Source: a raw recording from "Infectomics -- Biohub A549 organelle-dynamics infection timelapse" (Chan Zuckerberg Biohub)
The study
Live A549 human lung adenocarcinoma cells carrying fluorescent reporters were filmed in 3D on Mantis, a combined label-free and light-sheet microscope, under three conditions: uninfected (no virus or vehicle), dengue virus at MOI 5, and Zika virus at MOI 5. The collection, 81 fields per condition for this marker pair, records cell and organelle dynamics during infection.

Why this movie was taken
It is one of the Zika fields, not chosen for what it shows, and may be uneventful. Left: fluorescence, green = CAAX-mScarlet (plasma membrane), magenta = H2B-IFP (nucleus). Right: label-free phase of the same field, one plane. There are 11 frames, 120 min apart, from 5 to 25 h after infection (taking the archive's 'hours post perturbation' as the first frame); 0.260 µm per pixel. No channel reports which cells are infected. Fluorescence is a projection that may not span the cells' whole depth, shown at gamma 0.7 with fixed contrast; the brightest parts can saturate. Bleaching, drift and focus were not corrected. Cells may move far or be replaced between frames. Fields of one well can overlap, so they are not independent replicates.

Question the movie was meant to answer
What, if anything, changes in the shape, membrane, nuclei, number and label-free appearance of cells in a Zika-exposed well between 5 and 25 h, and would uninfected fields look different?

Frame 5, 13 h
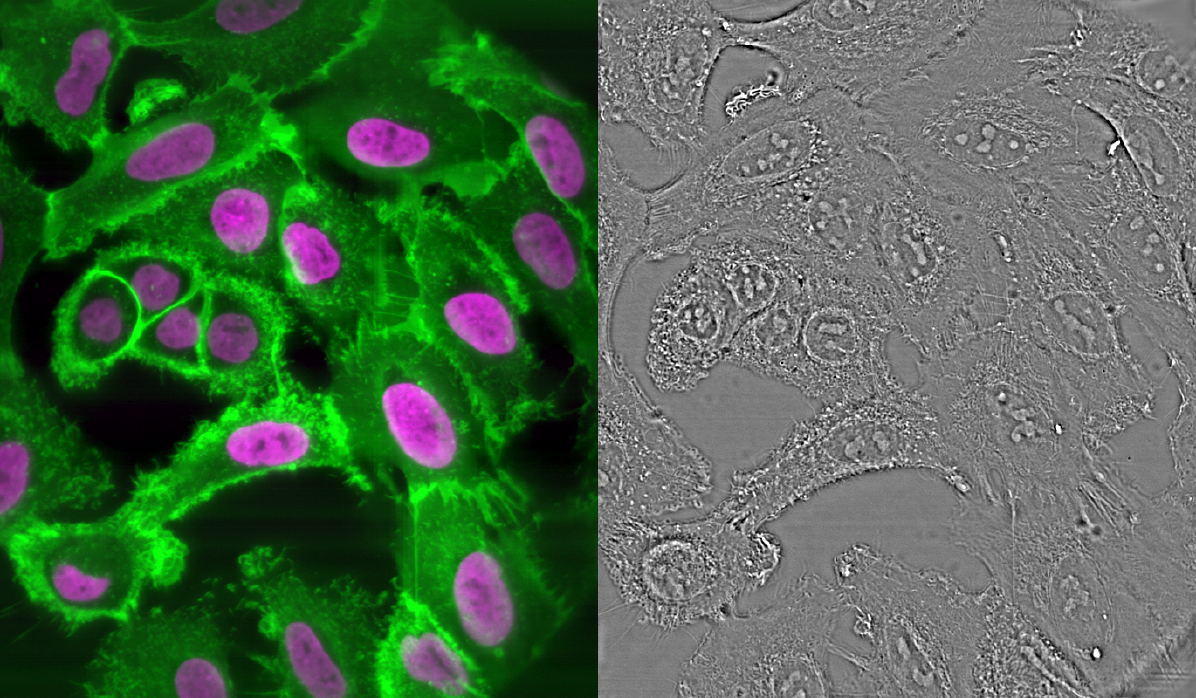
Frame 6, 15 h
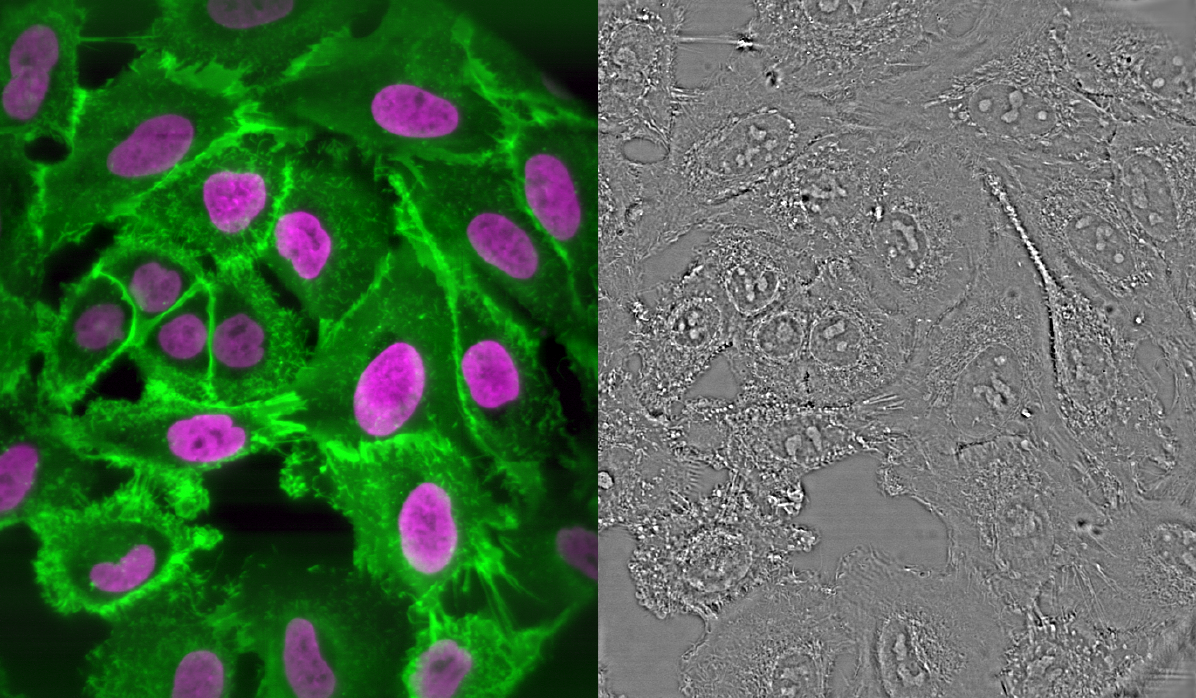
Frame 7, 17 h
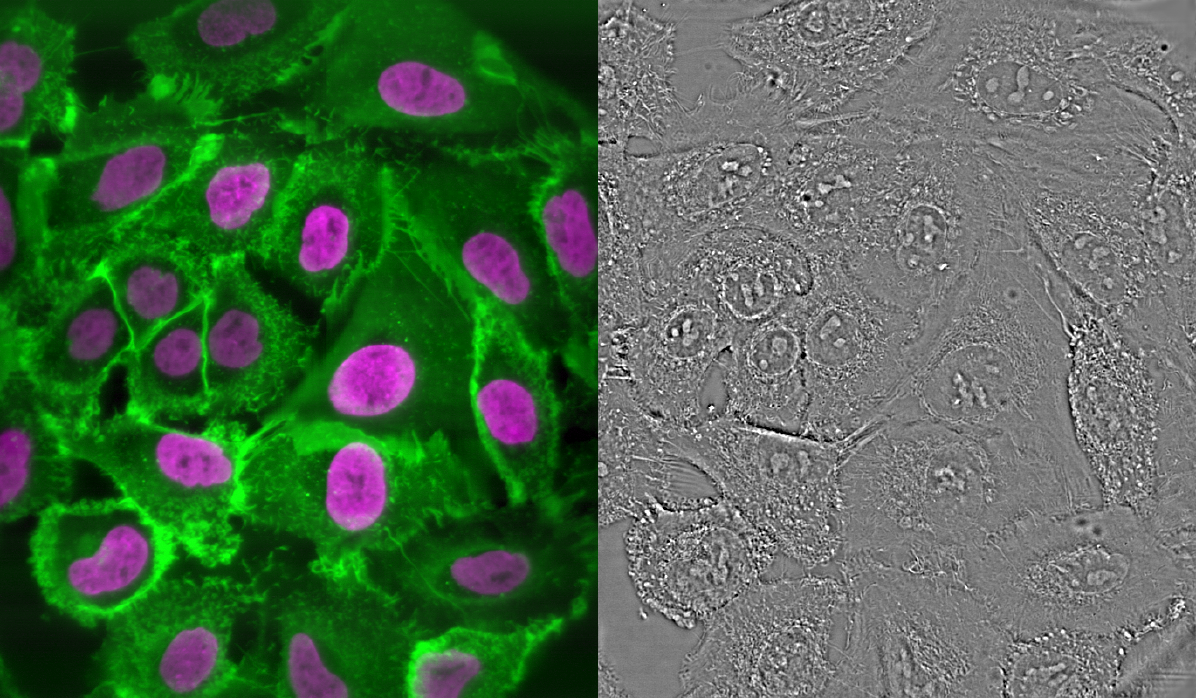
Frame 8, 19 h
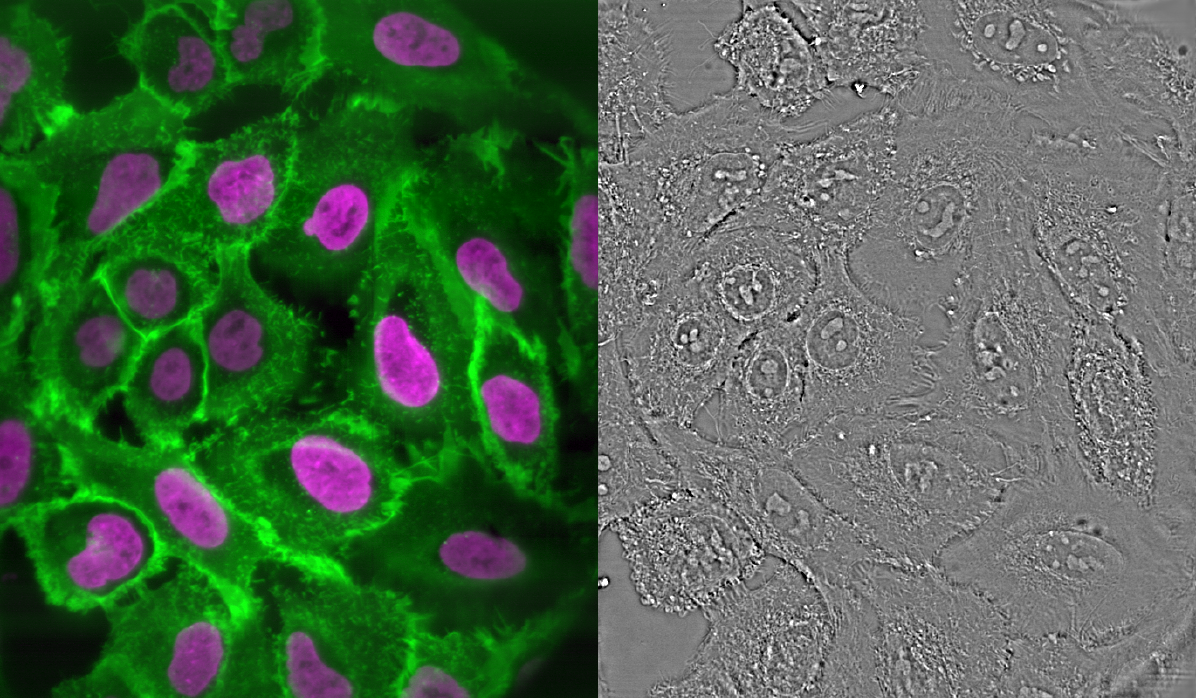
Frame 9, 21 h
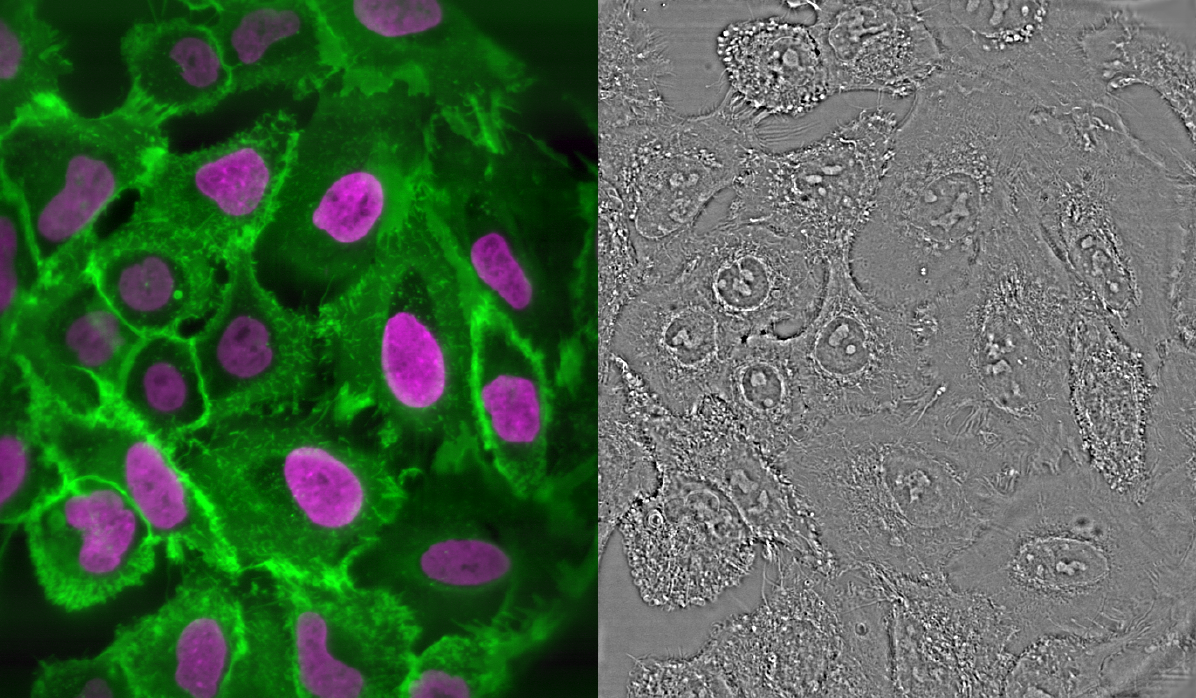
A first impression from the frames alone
Nuclear indentation precedes vacuolation by hours and progresses to a horseshoe, then loss of visible H2B area. The nucleus is wedge-shaped at 13 h, bean-shaped at 15 h, notched at 19 h, lobed at 21 h and a horseshoe around a cytoplasmic hollow at 23 h. By 25 h vacuoles fill the hollow and only a small H2B patch remains. No other cell deforms this persistently. From other work, flavivirus replication compartments on the ER sit beside the nucleus and Zika can cause strong vacuolation. If this is such a compartment, nuclear shape would be a label-free warning up to about 10 h ahead of vacuolation. A contracted cell pressing its Golgi-centrosome region into the nucleus is an alternative, and part of the early wedge and of the final H2B loss may be incomplete projection depth.

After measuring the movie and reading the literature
Kidney-shaped nucleus folds before one cell sickens
In a Zika-exposed well, one lung cell's nucleus was notched when it came into view, stayed notched for hours, then folded into a horseshoe as vesicles appeared beside it; notched nuclei also occur in uninfected cells, so this single case cannot be used as a sign of infection.

The claim that matters, a Zika compartment denting the nucleus as an early warning, could not be tested: no channel shows infection, ER, Golgi or centrosome, and the full sequence was seen in one cell, with none in five other movies.

That cell enters the Zika-exposed field from the lower left at 11 h with its nucleus already notched. The nucleus is crescent- to bean-shaped from 13 to 17 h, notched at 19 h, lobed at 21 h and a horseshoe at 23 h. By 25 h only a small lumpy H2B patch remains. The notch turns with time but always faces the granular hollow, and no H2B pixel in the contours is saturated.

The measured course differs from the first reading. Depth is about 2 µm from 15 to 19 h, then 3.0 and roughly 6.8 µm at 21 and 23 h. The first clear ring-shaped vesicle is in phase at 21 h, so the dramatic folding accompanies vesiculation. Only the shallow notch precedes it, by 8-10 h, or less if the CAAX body seen at 17-19 h is an earlier vesicle. The projection probably shaped the early views: H2B area and summed signal rise about 2.6-fold from 13 to 17 h at unchanged mean. It may also explain part of the loss at 25 h. It does not readily explain the 23 h horseshoe.

Notches are not specific to Zika. Uninfected cells carry cleft nuclei over many hours without collapsing. In one uninfected cell a growing vacuole sits in a crescent-shaped nucleus, and the cell stays spread. Two dengue-well cells fill with vacuoles around nearly oval nuclei. Against this, kidney nuclei appear late in a second Zika field, which had the highest automated count of concave nuclei (22 of 72 nucleus-frames). The other Zika fields resembled uninfected ones (7/106 and 8/63 against 5/71 and 11/81), and the method merges touching nuclei.

The most economical account is an organelle mass indenting the nucleus of a thick cell, then folding during terminal stress. This is inference. The mass could be viral: in A549, Zika replication vesicles gather on one side of the nucleus, and live imaging shows viral ER clusters converging there. An ordinary Golgi-centrosome hollow would look the same.

The record reports nothing on nuclear shape. Beyond PMC13288479, all that is left as new is the live order of events in one cell. Blind scoring of full z-stacks across all 243 fields, with viral staining at the end, would decide.

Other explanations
1. Zika replication compartment or virus-induced aggresome indents the nucleus, then vesiculates (about 30%). For: ZIKV vesicles cluster on one side of the nucleus at the MTOC in A549 (PMC13288479); flavivirus ER clusters converge beside the nucleus (PMC10754076); kidney nuclei appear late in another Zika field, which also had the highest automated low-solidity fraction, 22 of 72. Against: no infection marker; most nuclei in this MOI 5 field stay convex (7 of 106 nucleus-frames below 0.93 solidity); the notch is present at 11 h; uninfected cells notch too.
2. A vacuole indents the nucleus mechanically without virus (about 5% for this cell). Seen in 1 uninfected cell: a refractile sphere grows from 15 to 25 h and the nucleus is concave around it from 21 h, the cell staying spread to the end of the movie. Against: here the first clear ring follows the notch, and the rings lie beside rather than filling it; an out-of-plane vesicle is not excluded.
3. Projection artefact as the whole explanation (about 5%). It can explain the small 13/15 h area and perhaps the 25 h loss; it does not readily give the horseshoe at 23 h, when area is 241 µm².
4. Pressure from neighbours (about 5%). At 13-15 h the migrator touches the upper right, near the side the notch then faces; at 21-23 h another nucleus abuts the convex side. Against: the notch is present at 11 h before that contact, and later faces away from the neighbour.

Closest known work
Nearest, opened in passages: PMC13288479. ZIKV and WNV replication vesicles cluster on one side of the nucleus in A549, at the MTOC, as aggresome-like structures. Same: virus, cell line, one-sided juxtanuclear mass. Differs: immunostaining at set times; the passages returned for indentation and deformation terms describe cluster position, not nuclear shape. Left as new: only the live order of notch, horseshoe and vesicles in one cell of unknown infection state.
PMC10754076 (opened passages): live imaging of ZIKV ER clusters converging beside the nucleus. Differs: ER reporter; no nuclear indentation in the passages returned.
PMC11496782 (opened section): label-free phase imaging of JEV-infected Vero cells with perinuclear convoluted membranes, NS3-confirmed, and bulky perinuclear structures at 24 h. Differs: virus and cell; no nuclear horseshoe described in that section.
PMC13517270 (opened): ZIKV NS3 drives a juxtanuclear compartment recruiting ER, Golgi and centrosome. Searches in it for kidney or indented nuclei gave no relevant passage.
PMC5915449 (opened passages): perinuclear ZIKV factory by EM.
PMC7697661 and PMC9555206 (search abstracts only): ZIKV-induced vacuoles in neural progenitors, called a signature of paraptosis in the second.
I recall older reports of kidney-shaped nuclei in ZIKV-infected cells but could not retrieve one; a lead only.

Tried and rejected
Automated concavity of all nuclei in six movies. From 13 h, nucleus-frames with solidity below 0.93: Zika 7/106, 8/63 and 22/72; uninfected 5/71 and 11/81; dengue 12/75 (counts from the printed fractions). Pooled this leans to Zika (37/241 against 16/152), but one field drives it, touching nuclei were merged, the same cells repeat over time, and there is one well per condition. It is no test of infection in either direction. It also lost the target cell at 23 h by merging it with its neighbour, so a local segmentation was used there.
Vacuolation always goes with nuclear indentation: rejected. Two of two dengue-well cells viewed closely are packed with vacuoles at 25 h around nearly oval nuclei.
Summed H2B as nuclear content: rejected, since the 2.6-fold rise at constant mean suggests changing depth coverage.
Not possible here: z-stack volume, infection staining, blind scoring of all 243 fields. No movie calls remained to view the unsampled frames of other movies.

